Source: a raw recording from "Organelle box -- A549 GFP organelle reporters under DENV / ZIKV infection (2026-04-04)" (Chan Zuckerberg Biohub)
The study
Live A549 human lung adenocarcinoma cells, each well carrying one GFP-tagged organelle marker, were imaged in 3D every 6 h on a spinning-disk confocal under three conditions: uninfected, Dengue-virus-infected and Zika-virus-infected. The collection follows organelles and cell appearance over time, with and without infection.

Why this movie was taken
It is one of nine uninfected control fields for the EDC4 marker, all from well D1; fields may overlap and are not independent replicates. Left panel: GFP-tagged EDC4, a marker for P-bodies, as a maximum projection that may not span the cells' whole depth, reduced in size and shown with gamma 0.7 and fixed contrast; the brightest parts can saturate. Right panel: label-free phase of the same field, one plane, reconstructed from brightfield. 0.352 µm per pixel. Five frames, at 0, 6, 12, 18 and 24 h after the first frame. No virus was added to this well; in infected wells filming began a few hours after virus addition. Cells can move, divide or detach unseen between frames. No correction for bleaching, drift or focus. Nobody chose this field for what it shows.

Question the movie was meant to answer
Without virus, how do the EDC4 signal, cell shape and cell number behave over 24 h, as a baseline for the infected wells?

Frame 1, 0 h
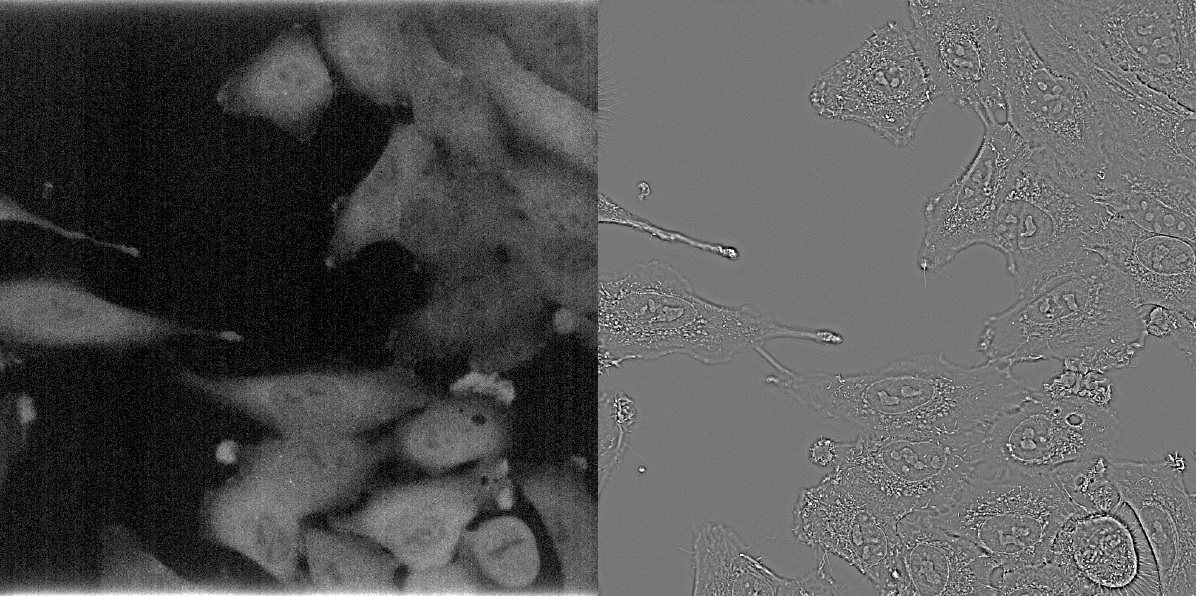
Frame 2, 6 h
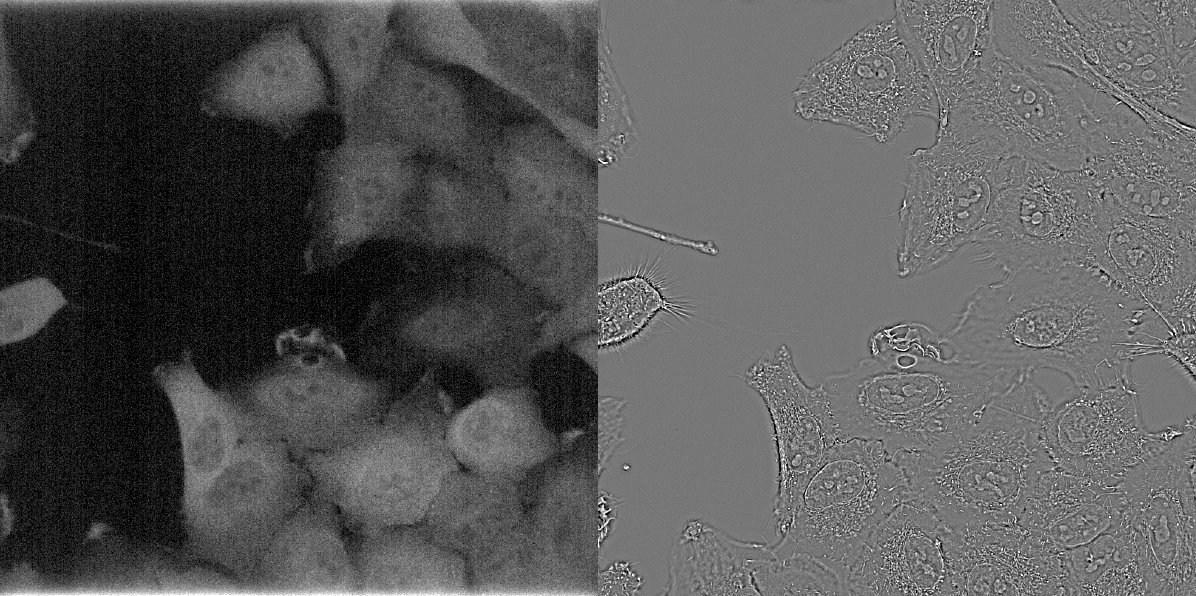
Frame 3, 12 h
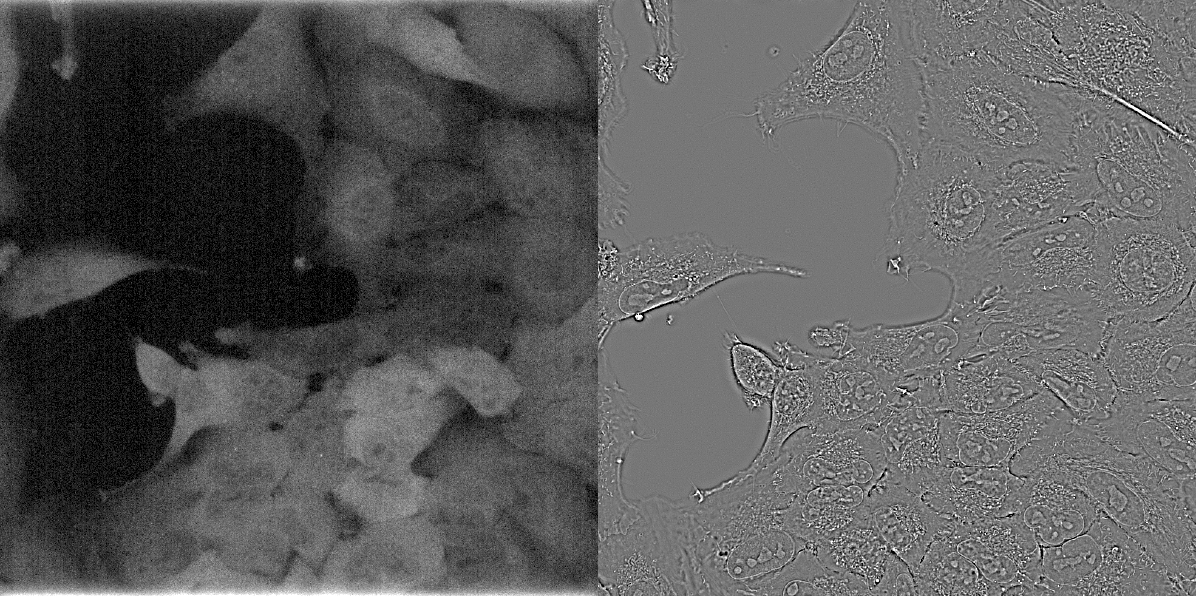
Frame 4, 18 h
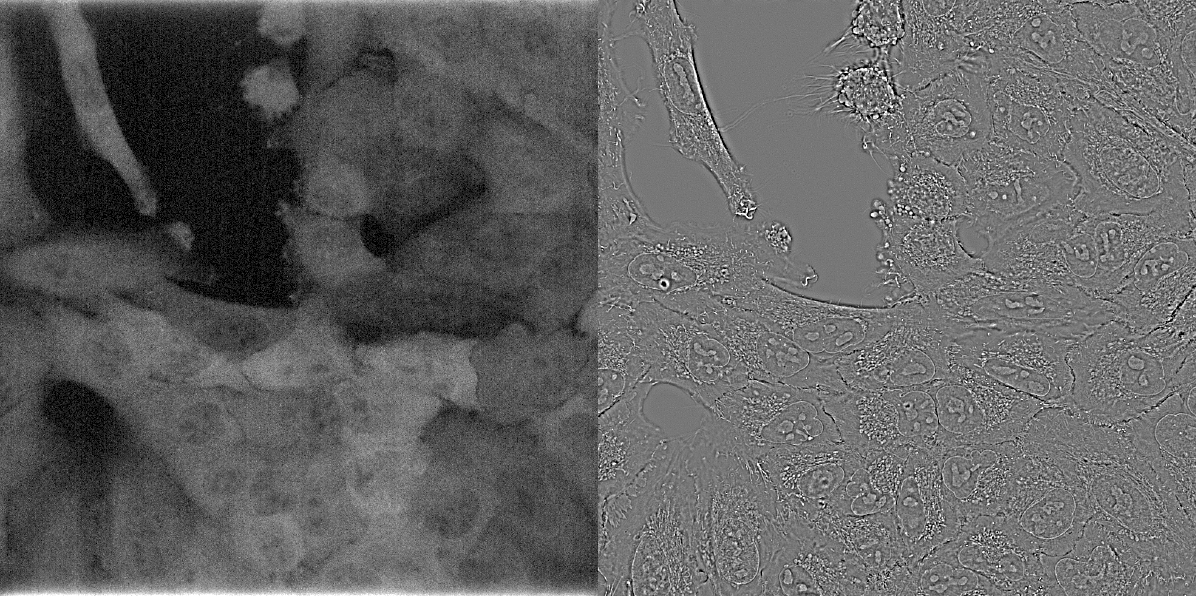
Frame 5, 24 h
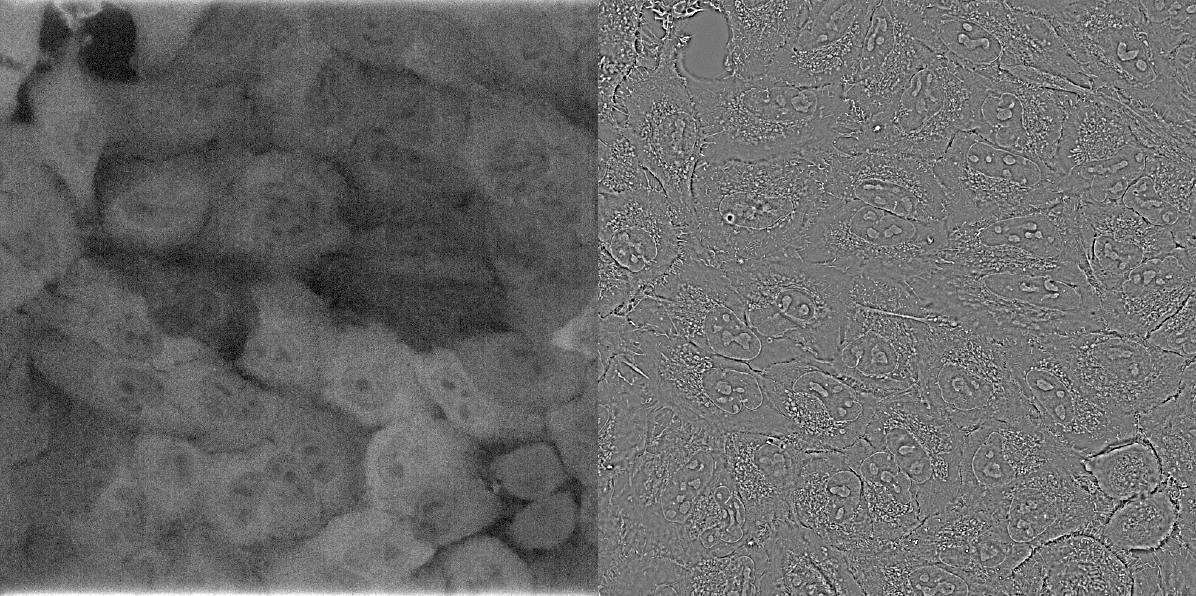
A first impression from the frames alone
The P-body scaffold reporter shows almost no P-bodies. Seen: EDC4 signal is diffuse in nearly every cell for 24 h, through sparse, crowded, compact and spread states, with only a few isolated specks at 0 and 12 h. The earlier comparison under the same display found bright puncta in a cell of another field of this well, so detection limits are not the whole story. Known: EDC4 normally concentrates in P-bodies. Inference: most cells may hold the tagged protein unassembled, the tag may weaken assembly, or part of the haze may not be EDC4; conspicuous condensation may be confined to a minority of cells. This affects any reading of P-body loss in infected wells.

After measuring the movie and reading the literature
Few P-body dots seen in EDC4 reporter cells
In one field of healthy lung cancer cells carrying a green tag meant to mark P-bodies, an automatic search found at most six dots in any of five frames over a day, but added test dots as bright as the background glow were missed about half the time, so the images cannot show whether the cells lack P-bodies.

What cannot be tested comes first: with no untagged cells, no co-stain and no raw z-stack, these movies cannot say why the tagged EDC4 looks diffuse. They can only show how often dots are detected and how bright a dot must be.

P-bodies are small cytoplasmic granules of mRNA-decay proteins, with EDC4 as a scaffold. Stained U2OS cells have about four to seven each outside mitosis. In this uninfected A549 field, a spot detector finds 6, 4, 2, 1 and 1 dots in the whole field at 0 to 24 h, and no cluster of five or more in 0 of 5 frames, that is, none at all. The observation stands. Cells were not segmented, so this is a count per field, not per cell.

It is not unique, nor universal. Of three other fields of the same well, one (U1) is equally free of clusters; the other two have clusters in 3 of 5 and 1 of 5 frames. One Zika and one dengue field have them in 10 of 10 frames. So bright puncta can be displayed, and they are scarce here. The infected excess goes against a simple statement that the reporter never works, but with one well per virus and puncta already present at the first frame it is not evidence for a viral effect, nor does it exclude one.

Projection, size reduction and noise could have produced much of the near-absence. Added test dots are recovered in 45-58% of cases at a peak of 0.2, the level of the haze, and in 7-22% at 0.15; only at 0.3 are 93-100% found. Dots detected in the main movie sit at this edge. The first reader was right that limits are not everything for bright dots, but ordinary dim ones could be present unseen.

Measurements that pull other ways: strongly punctate areas in the infected fields have less haze than their frames (0.09-0.17 against 0.22-0.24), which suits a mixed line or real redistribution, though moderately punctate areas do not (0.19-0.23). The nucleus is nearly as bright as its surroundings (median 0.92 at 24 h in ten nuclei), which suits free fluorescent protein, autofluorescence or out-of-focus light; but GFP-EDC4 has been seen in nuclei. One cell's box has 45-62 puncta, many more than usual for P-bodies, so their identity is open.

Best reading, about 55%: a weak reporter near its detection floor, with uneven expression or assembly between cells as the main rival. The practical point is narrow: in this field, loss of P-bodies could not be measured, because almost none are detectable to begin with. Staining untagged and tagged cells for EDC4, DCP1A and DDX6 at full resolution would decide.

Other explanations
Causes of the diffuse look (with the above, summing to about 100%):
1. Mixed line, about 20%: few cells express enough functional tag. For: haze in strongly punctate boxes 0.09-0.17 against 0.22-0.24 frame median. Against: moderately punctate boxes in DENV5 and U7 have ordinary haze, 0.19-0.23; the boxes include background and thin spread cells.
2. Protein really unassembled, or tag hinders assembly, about 15%. GFP-EDC4 lacking its C-terminus makes no P-bodies; nothing here tests it.
3. Defocus, bleaching, crowding or other, about 10%. Density falls in main (3.8 to 0.3) and U1 (5.9 to 0.5), less in U7 (9.7 to 1.3), not clearly in U5 (5.5 to 3.8); spot counts are tiny.
Separate questions, not settled:
- Are bright puncta P-bodies? About 20% that they are other granules: 45-62 detected in a box around one ZIKV8 cell, against 4-7 P-bodies per U2OS cell. The phase test gave no consistent match, but it is weak (one plane).
- Does virus raise puncta? Clusters in 10 of 10 infected frames against 4 of 20 uninfected. This is one field and one well per virus, and punctate cells are present in the first frame, which is already hours after virus addition. So a virus effect is neither shown nor excluded.

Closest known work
PMC3534667 (opened, passages; nearest): U2OS cells stained for Hedls (EDC4) have 4+/-2 P-bodies in G1, 7+/-3 in S/G2, none in mitosis. Same structure; different line, antibody, full resolution.
PMC5840268 (opened, passages): GFP-EDC4 can be nuclear, EDC4 is found in nuclear fractions, and a C-terminal deletion abolishes P-bodies. So nuclear haze can be EDC4.
PMC9987799 (opened, passages): nucleus-targeted EDC4 forms nuclear dots, or is diffuse with NBDY in 59% of cells.
PMC7682878 (opened, passages): weak knock-in tags are indistinguishable from background. The tag type here is not stated.
PMC11037917 (opened, nothing relevant found). PMC4430274 (abstract opening only): EDC4/Dcp1a assembly into P-bodies studied in macrophages.
Left as new: only that this archive's EDC4 fields show few detectable puncta, a note about this reporter rather than a biological finding.

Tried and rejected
First detector without debris masking gave 21, 13, 5, 6, 1 spots in main (z>6); several top hits lay at cell edges and debris, so it was replaced. The mask also removes cell margins and may drop true puncta there. Phase match of puncta: no consistent signal. Steady loss of puncta with time: not uniform across fields. A last targeted search for endogenously tagged EDC4 counts was refused, no searches left; earlier searches found no A549 count.

